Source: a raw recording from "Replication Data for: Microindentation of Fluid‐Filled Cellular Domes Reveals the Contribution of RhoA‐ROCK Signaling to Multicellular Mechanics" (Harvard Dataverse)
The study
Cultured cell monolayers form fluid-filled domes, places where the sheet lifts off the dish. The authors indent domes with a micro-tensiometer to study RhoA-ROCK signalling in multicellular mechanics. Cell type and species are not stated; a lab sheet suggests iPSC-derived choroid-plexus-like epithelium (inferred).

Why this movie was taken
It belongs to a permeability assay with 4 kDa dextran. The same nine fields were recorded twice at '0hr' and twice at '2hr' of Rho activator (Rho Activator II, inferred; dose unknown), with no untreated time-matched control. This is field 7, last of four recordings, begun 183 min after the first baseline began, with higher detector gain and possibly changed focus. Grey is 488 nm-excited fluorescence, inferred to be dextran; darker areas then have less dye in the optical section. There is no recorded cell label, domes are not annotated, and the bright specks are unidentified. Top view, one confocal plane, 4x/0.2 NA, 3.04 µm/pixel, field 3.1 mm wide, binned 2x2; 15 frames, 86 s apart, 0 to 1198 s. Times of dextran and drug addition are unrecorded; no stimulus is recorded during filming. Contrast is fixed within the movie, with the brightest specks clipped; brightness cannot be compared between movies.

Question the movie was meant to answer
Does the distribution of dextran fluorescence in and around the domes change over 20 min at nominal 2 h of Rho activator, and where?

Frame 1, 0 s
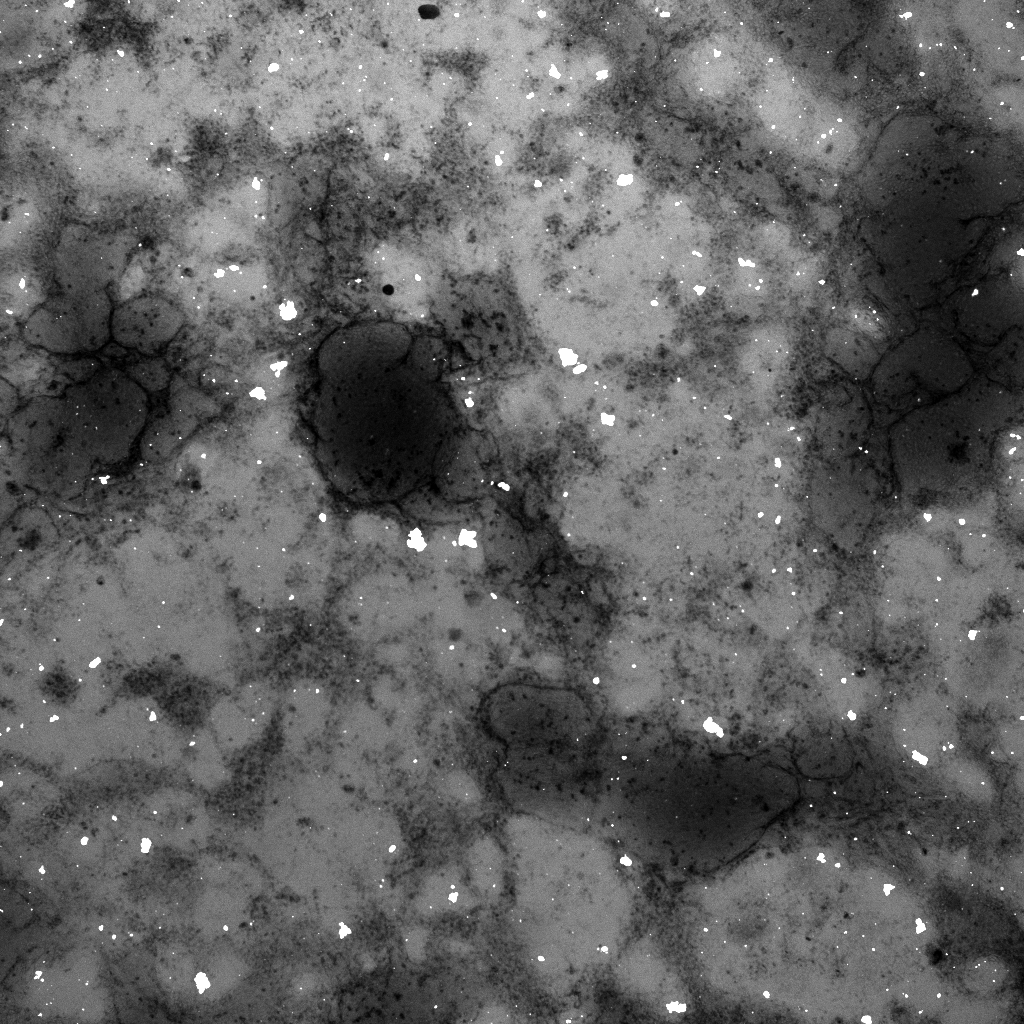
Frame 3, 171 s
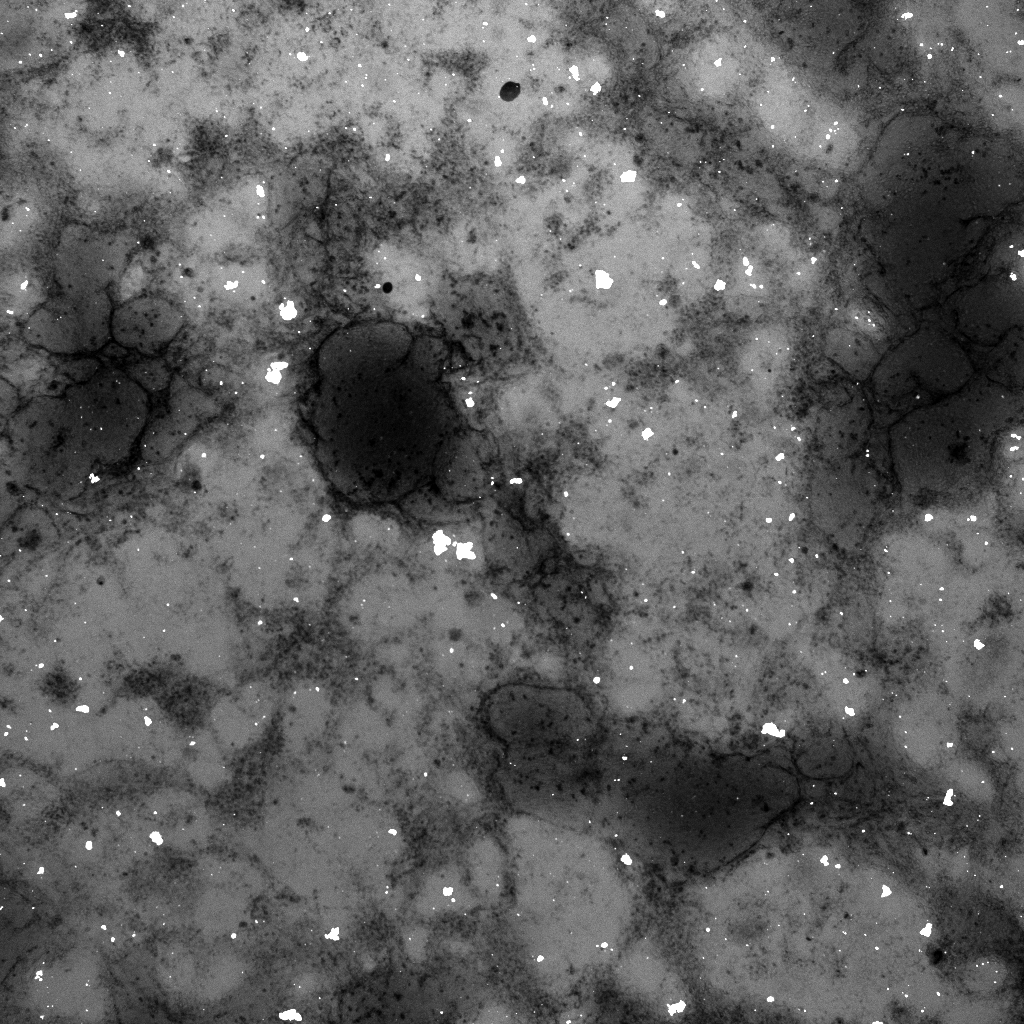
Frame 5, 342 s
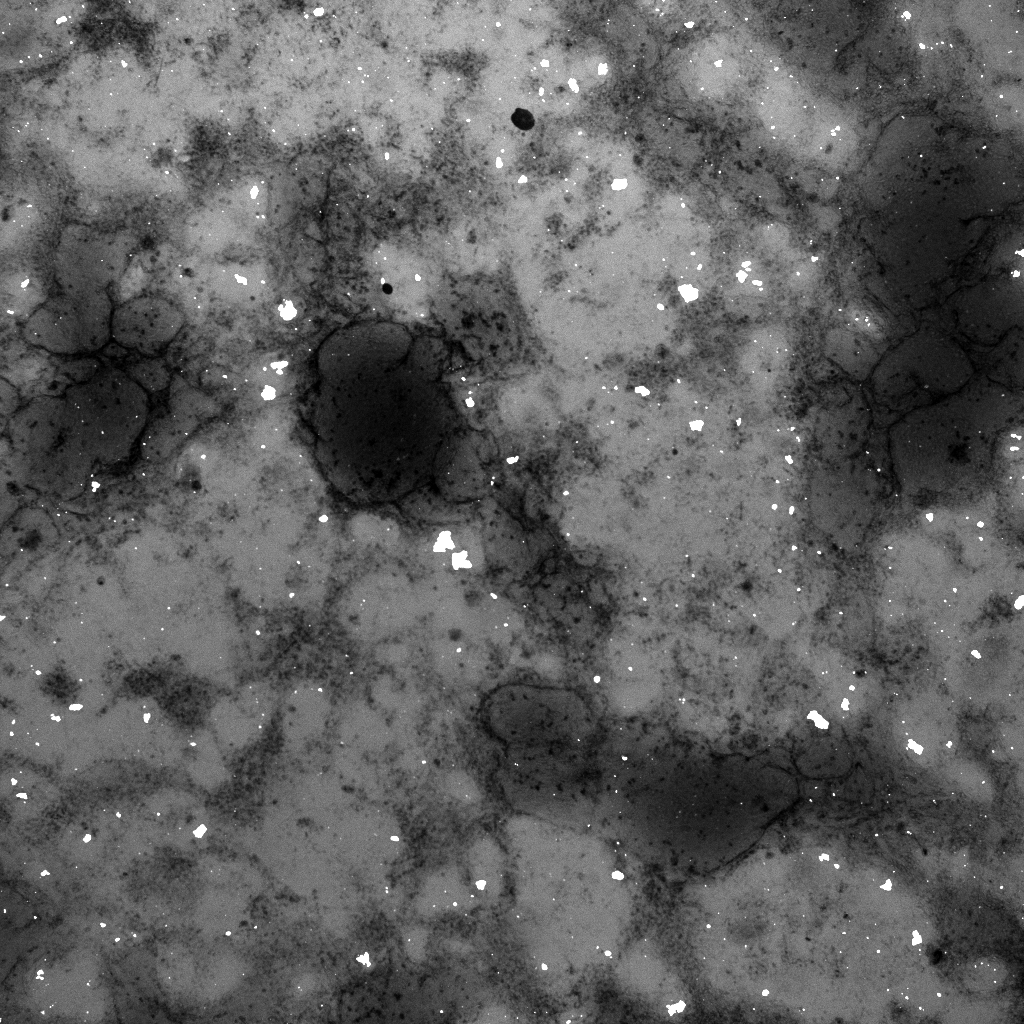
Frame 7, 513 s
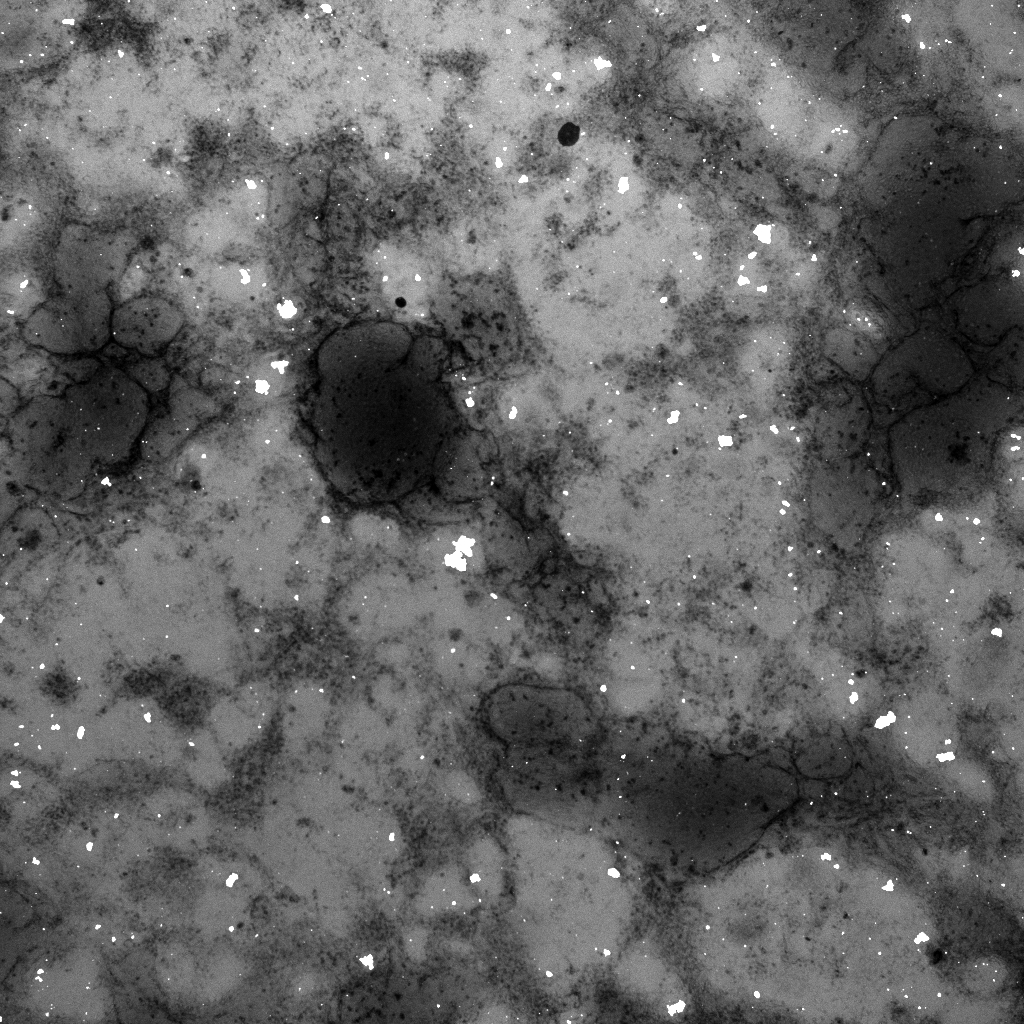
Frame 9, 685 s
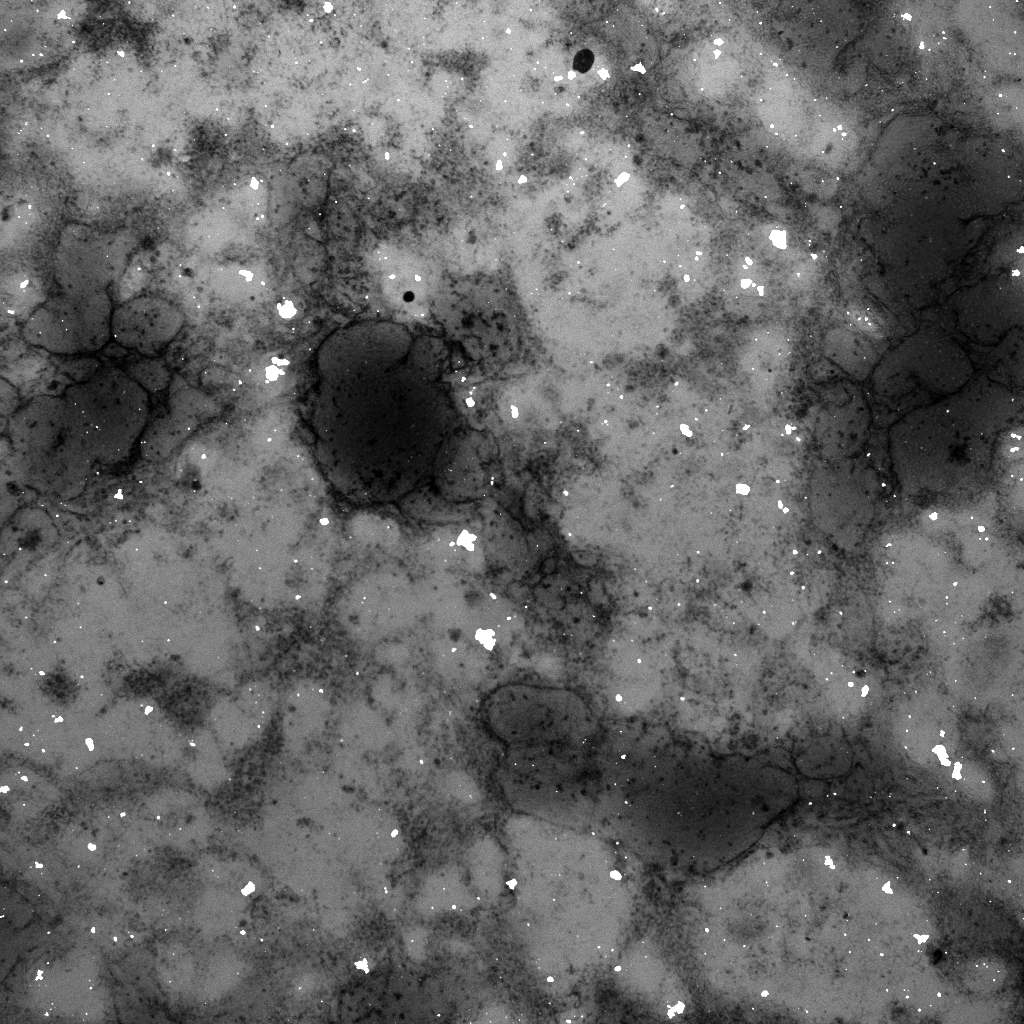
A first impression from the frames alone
Neighbouring domes in one sheet differ: one gains dextran signal steadily, the other barely changes. Seen: by the earlier readings, the lower dome rises near-linearly from about 26% to 34% of the flat sheet's signal and its neighbouring lobe from about 37% to 43%. The rounded dome in the same frame cannot be separated from field-wide drift. No front or jump appears and the partitions hold. Inference: permeability, or wall-area-to-volume ratio, may be set dome by dome, so a field average would hide the response. A shallower dome fills faster at equal wall permeability, so a leakier junction is not required. Part of the lower rim also moved inward by about 4 µm, so settling is a live alternative.

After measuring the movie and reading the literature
Neighbouring cell domes gain dye at different speeds
In one sheet of cultured cells, three of nine measured fluid-filled blister regions brightened with a fluorescent dye clearly faster than their neighbours, and were the same three fastest in a recording begun 23 minutes earlier; the fastest was also slowly drawing inward, so leaking and sinking cannot yet be told apart.

The test that would decide the cause, dome height measured separately from dye content, cannot be run on this single-plane data. What follows is what can be seen.

Relative to the flat sheet, the lower dome rose from 26.1 to 34.9% in 20 min and its lobe from 37.7 to 44.5%, almost linearly, while the rounded dome went from 11.3 to 13.6%. Nine of nine dome regions outpaced all 60 sheet discs, but only three (lower dome, lobe and upper-right dome) were clearly fast. A small opaque object did not brighten. The gain steps down at the partition to the right lobe, after a graded shoulder. So the difference is local and not drift, but is a range rather than two classes.

In the recording begun 23 min earlier the same three regions were fastest, at similar rates. Among the other six the order was not reproducible (rho 0.49, p=0.33), and the right lobe changed sign. Unequal gain appears in all three other nominal-2 h fields, but in field 9 only because one region fell. The single baseline movie is too noisy to show absence, and there is no untreated time-matched control, so Rho activation cannot be credited.

Two causes compete. Leak into a mixed lumen predicts equal recovery of the missing signal throughout a dome. The lower dome shows this (9.6-11.1% in every brightness bin), the upper-right dome does not (4.5-10.3%). A roof sinking in proportion to its height would give the same pattern, and the lower dome is drawing in: its east rim moved about 4 µm inward and its surface converged by 1.0%, against 0.17% scatter in the sheet. The three fastest regions also have the three most negative strains in this field, and the lower dome had contracted relative to the sheet between recordings. Against sinking alone, within the earlier run it gained as fast without measurable contraction, and over 24 regions in four movies gain is unrelated to contraction (rho -0.20, p=0.35). I put dye entry as the main source at about 45% and settling alone at 35%.

That shallower domes simply fill faster is not favoured: regions starting at 26-31% gained 1.5 to 8.9 points. But brightness is a poor proxy for height.

The dataset record has no dome-level result, and the paper was not readable. Patchy, transient macromolecule leak, its increase with RhoA activation, and dome collapse ascribed to leak are already reviewed (PMC8305272). What is left as new is the dome-by-dome kinetics in one field, with the cause untested.

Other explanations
1. Settling or flattening with unchanged dye inside (about 35%). For: rim 4 µm inward; strain grows with signal (-0.54, -0.76, -1.00, -1.24%; sheet controls there drift -0.06 to -0.51%); the fastest field-2 dome also converges (-0.60%); self-similar height loss of 11% gives the same deficit scaling, and a hand estimate (height/radius 0.4 assumed) predicts about 1 µm and 1% strain. Against: run 3 gain without measurable contraction over its 9 min; no relation over 24 regions; the right lobe shares the leftward motion but gains little.
2. Equal permeability, shallower domes filling faster (about 10%). Against: regions starting at 26-31% of sheet gain 1.5 to 8.9 points; over 15 segmented run-4 domes rho with start 0.36, p=0.19, with area 0.10, p=0.73. Brightness is only a height proxy, so not excluded.
3. Illumination, detector or focus drift (about 5%). Against: sheet discs and opaque object; texture correlation 0.89-0.99 and steady contrast.
4. Dye uptake or binding by roof cells (about 5%): untestable without a cell label.
Rho activation as cause is untestable: no untreated time-matched control, baseline underpowered.

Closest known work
Nearest opened: PMC8305272 (The Epithelial Cell Leak Pathway, review; passages opened). It describes Richter et al., where macromolecule passage in MDCK II, Caco-2 and HT-29/B6 sheets was localised to transient sites open 30 min or less; RhoA activation increasing leak-pathway permeability in MDCK II; and Cattaneo et al. 2011, attributing dome collapse under shear to permeability without measuring it. Same: uneven macromolecule leak, Rho link, leak tied to dome collapse. Left as new: dye-signal kinetics dome by dome, with the same three fastest over about 43 min.
PMC10690596 (AFM of domes; passages opened): dome contraction presumably from local disruption of epithelial integrity or a permeability change. Differs: mechanics, no dye.
PMC12238380 (lumen fusion; passages opened): dextran excluded from MDCK and pancreatic lumens, not epiblast. Differs: between systems, not neighbours.
PMC9079111 (organoid permeability protocol; one passage opened): individually imaged organoids, propidium iodide. Differs in tracer and geometry.
Richter, Cattaneo and Latorre themselves were not opened.

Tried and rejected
Corrected after checking: (a) my claim that each dome keeps its relative speed. Rank correlation between runs is 0.85 over nine regions (p=0.004) but 0.49 (p=0.33) without the three fastest, and the right lobe changed sign (-3.7, then +1.7). (b) '2- to 3-fold within each field': segmented slopes differ 1.6-fold (field 2), 1.9-fold (field 1) and 3.2-fold (field 9). (c) the lower dome's between-run strain 'near sheet-control values': it is opposite in sign to the controls.
Also against: in run 3 a small-tile null reached 4.90, about the segmented lower-dome slope of 4.93; larger discs reached only 3.13.
Not decisive: texture contrast; deficit scaling; gain versus strain (edge patches share pixels); gain versus brightness or area. The large moving dark object was unusable as a black reference. Cross-run strain may include a focus change.

